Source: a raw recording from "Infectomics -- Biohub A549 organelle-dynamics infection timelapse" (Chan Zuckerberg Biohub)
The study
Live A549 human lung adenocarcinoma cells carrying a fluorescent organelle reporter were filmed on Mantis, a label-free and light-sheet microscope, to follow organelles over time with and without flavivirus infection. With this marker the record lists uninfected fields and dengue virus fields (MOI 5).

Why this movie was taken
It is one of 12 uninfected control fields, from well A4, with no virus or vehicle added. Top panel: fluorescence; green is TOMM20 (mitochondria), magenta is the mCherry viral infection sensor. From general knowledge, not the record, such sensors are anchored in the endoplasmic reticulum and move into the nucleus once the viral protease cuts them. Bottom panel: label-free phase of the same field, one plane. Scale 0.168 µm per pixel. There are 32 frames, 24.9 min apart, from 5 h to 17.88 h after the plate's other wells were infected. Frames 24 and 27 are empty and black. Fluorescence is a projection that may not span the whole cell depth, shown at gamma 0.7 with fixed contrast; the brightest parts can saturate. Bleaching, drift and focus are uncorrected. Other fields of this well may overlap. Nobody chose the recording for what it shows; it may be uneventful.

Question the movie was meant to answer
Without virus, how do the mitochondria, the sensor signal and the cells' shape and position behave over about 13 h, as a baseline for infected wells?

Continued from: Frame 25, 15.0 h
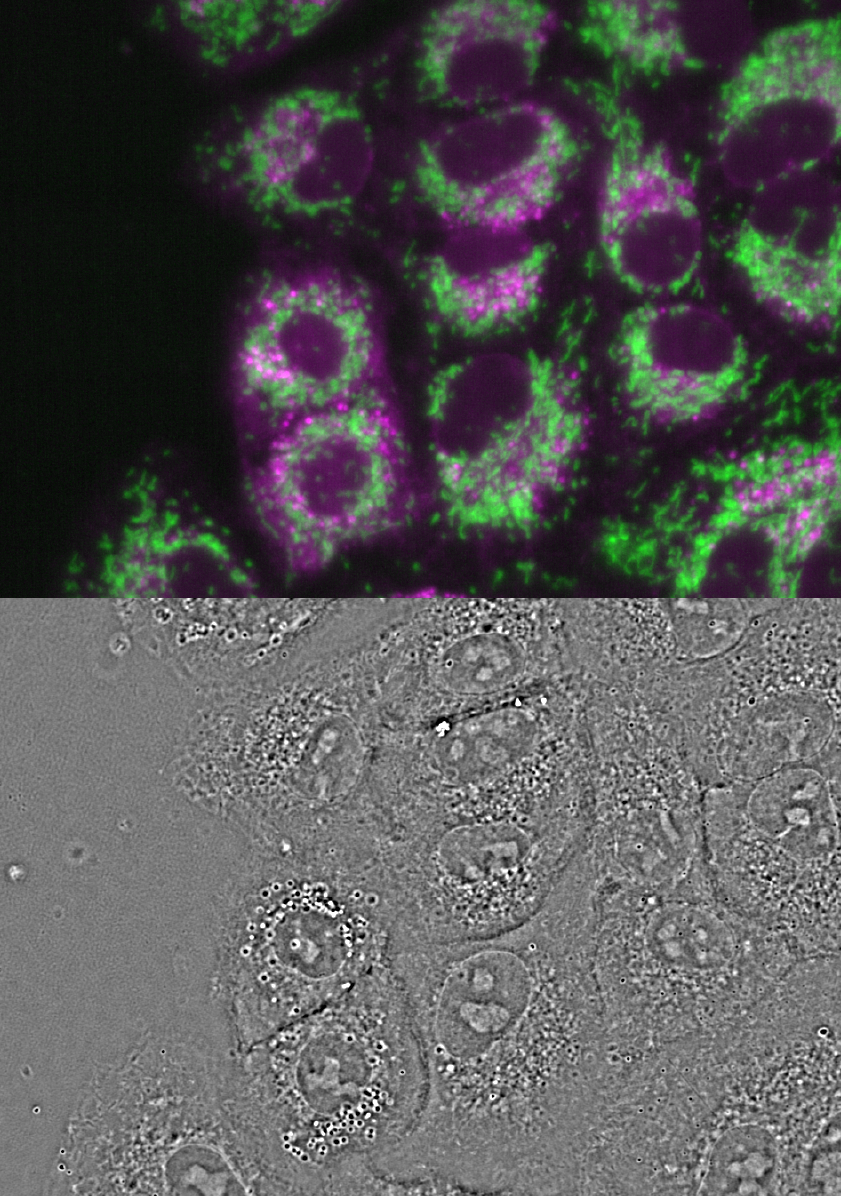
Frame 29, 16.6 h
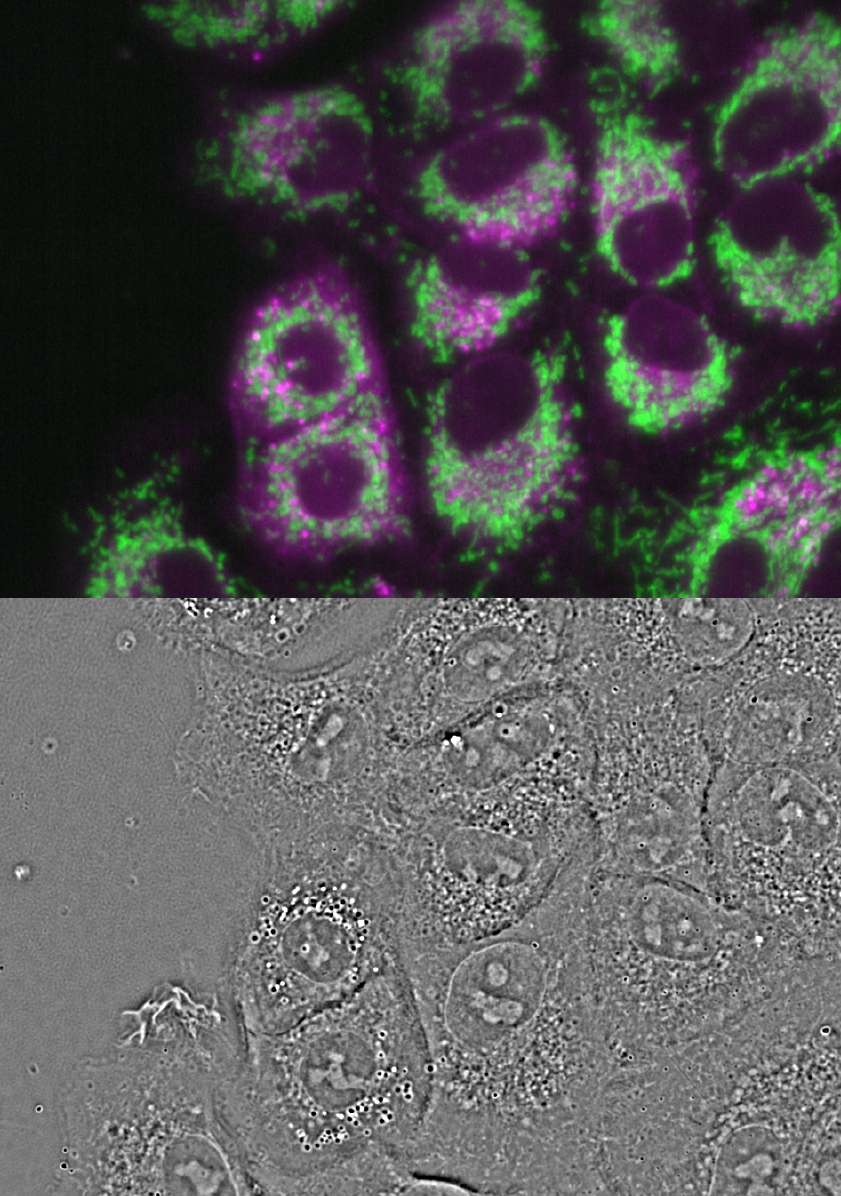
The free margin is where this uninfected patch stays most active. The lowest margin cell raises a small ruffle at 16.2 h beside the compact pair, and by 16.6 h it has grown into a crest of branching folds. This suggests actin assembly lifting a poorly adhered lamella; short mitochondria are scattered in the lamella behind the crest but do not fill the crest itself, and the nucleus stays put. The cell at the top edge draws back into a thick, steep edge by 15.4 h, leaving radiating retraction fibres, and has spread in again by 16.2 h, with a smooth, curved edge at 16.6 h. That could be mitosis just outside the field, but ordinary retraction would look the same.

The compact pair redistributes its refractile granules, perhaps lipid droplets: the lower cell's cluster spreads from the side of the nucleus away from its partner around one flank.

The third division's daughters keep their mitochondria away from their shared side, so this polarity outlasts respreading. The lower daughter's sensor now sits against its nucleus inside the mitochondrial crescent, and at 16.6 h its sister's excess looks smaller. No nucleus shows a sustained rise in sensor.

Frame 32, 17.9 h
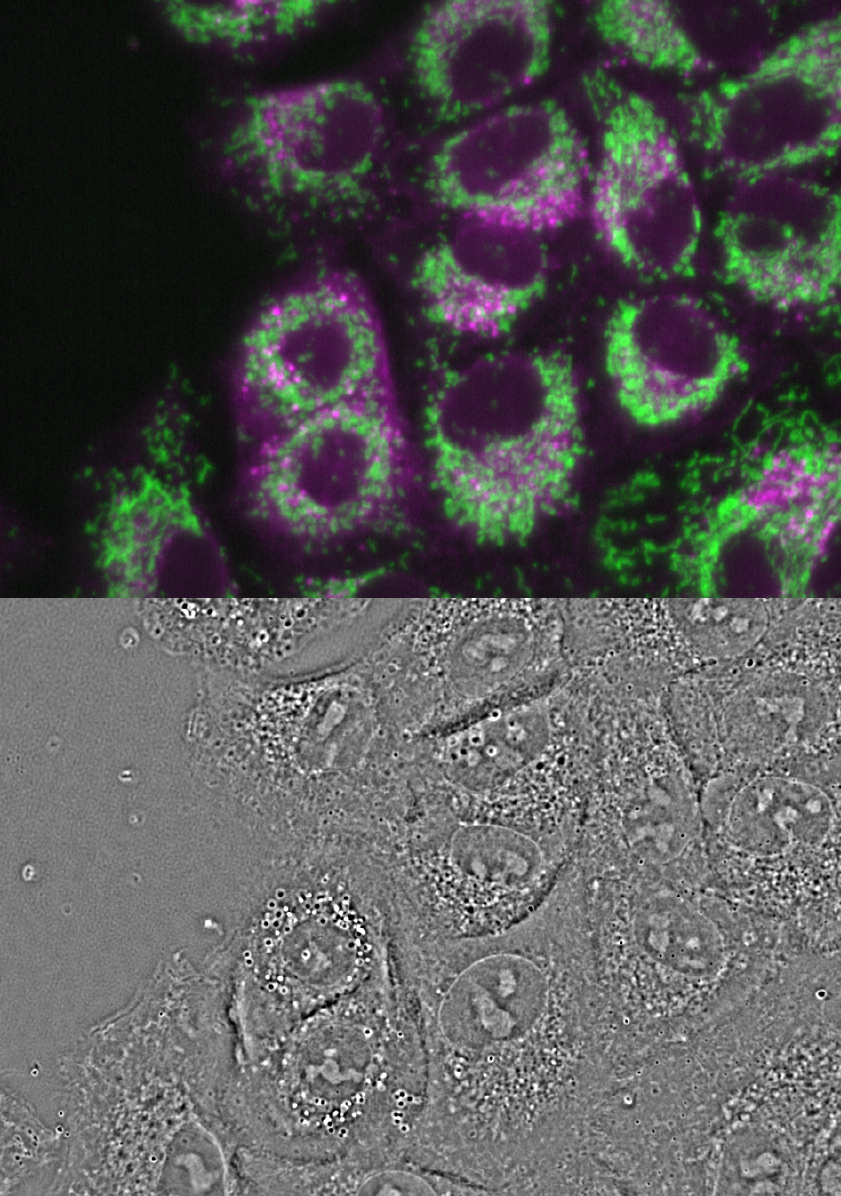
The lowest margin cell turns its ruffling edge into a lasting protrusion. The folded crest is gone by 17.0 h, when a lamella already reaches about 9 µm beyond the crest's outer rim, alongside the compact pair. By 17.9 h its tip has slipped back a few micrometres, yet it still lies some 15 µm ahead of the flat edge behind the crest. Short mitochondria are inside the new lamella as soon as it appears. The crest was nearly free of them 25 min earlier, so actin-driven spreading probably leads and microtubule transport follows closely, but the interval is too long to show the order.

The compact pair stays pressed together. The lower cell keeps its mitochondrial ring, and its granules remain on the side of the nucleus away from its partner, with a small group moving out along one flank.

In the third division's upper daughter the nucleus changes from round to a tilted oval as mitochondria extend down one flank, perhaps because neighbours squeeze it; its sister keeps the crescent. The large cell's longer peripheral threads at 17.9 h follow a blurred frame, so fusion is unproven.

No nucleus shows a sustained sensor rise through the end. This baseline therefore includes three divisions, unequal sensor inheritance, mild nuclear haze and continual mitochondrial repositioning, all without virus.

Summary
These uninfected A549 cells kept dividing, moving and rearranging their organelles throughout. Three cells divided: the uppermost large cell (rounded by 7.5 h, two daughters by 7.9 h), a margin cell (cleaved by 11.2 h) and a tapered cell inside the patch (rounded at 13.3 h, daughters by 13.7 h). Each lost sharp nucleoli while still flat, then rounded on retraction fibres with its mitochondria scattered through the body in short pieces, and cleaved within about an hour. The daughters flattened and regained nucleoli, with mitochondria excluded from rebuilt nuclei. The actin cytoskeleton probably drives the rounding and spreading, while microtubules place the mitochondria.

Interphase cells kept mitochondria crowded around the nucleus or massed on one side. At the free margin one cell held scattered mitochondria in its lamella from the start, and its nucleus, pushed aside by a dividing neighbour, returned to its former place by 10.0 h. The lowest margin cell threw up a nearly mitochondria-free crest at 16.6 h and had a lamella with mitochondria there by 17.0 h. The compact pair moved apart from 18 to 29 µm between nuclei by 8.3 h, rejoined by 9.6 h and never divided. Sensor puncta followed the juxtanuclear region, and no nucleus showed a sustained rise; the brightest nuclei, in the margin cell and the pair, faded.

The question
The movie answers partly. Without virus, mitochondria stay mainly perinuclear and reposition continually (5.0, 12.1 and 17.9 h), with no lasting shift to fragments or networks. The sensor stays mostly cytoplasmic and punctate; nuclear haze is mild and does not climb, staying near or below a quarter of full scale. Cells ruffle, migrate and round for mitosis (7.5, 10.8 and 13.3 h), so rounding, scattered mitochondria or brief loss of sensor exclusion alone would not indicate infection. In one dengue field of this experiment at the same contrast, several nuclei fill with sensor to saturation, far above this haze.

Focus changes, projection depth and 25-min intervals leave fusion, fission and absolute nuclear signal unresolved. Two frames are empty, and this is one control field set beside one infected field, so it cannot show how reliably the sensor discriminates infection.

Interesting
1. Sisters often place mitochondria and sensor puncta on opposite outer sides of their nuclei (12.1 and 15.0 h), in the third division until 17.9 h. Inherited centrosome position could set this axis. The pattern is fairly clear, the cause a guess. Label centrosomes, and briefly depolymerise microtubules after division.

2. Sensor signal is unequal between sisters in all three divisions: nearly twofold in the first, about 1.5-fold in the second once both were flat, and up to about 1.5-fold but variable in the third. Mitochondrial signal is usually closer to equal. Long-lived compartments may be partitioned unevenly, and in the first mother the puncta were already lopsided before cleavage. Confidence is moderate, because cell height and overlap affect a projection. Measure whole-volume sensor through many divisions with a lysosome label.

3. The compact pair keeps large refractile granules, near-circular mitochondrial rings and comparatively strong sensor in cytoplasm and nucleus, without dividing. They may be sisters sharing a metabolic or stressed state. The association is visible, but from one pair, so confidence is low. Stain neutral lipid and lysosomes, add a cell-cycle reporter, and compare traced lineages.

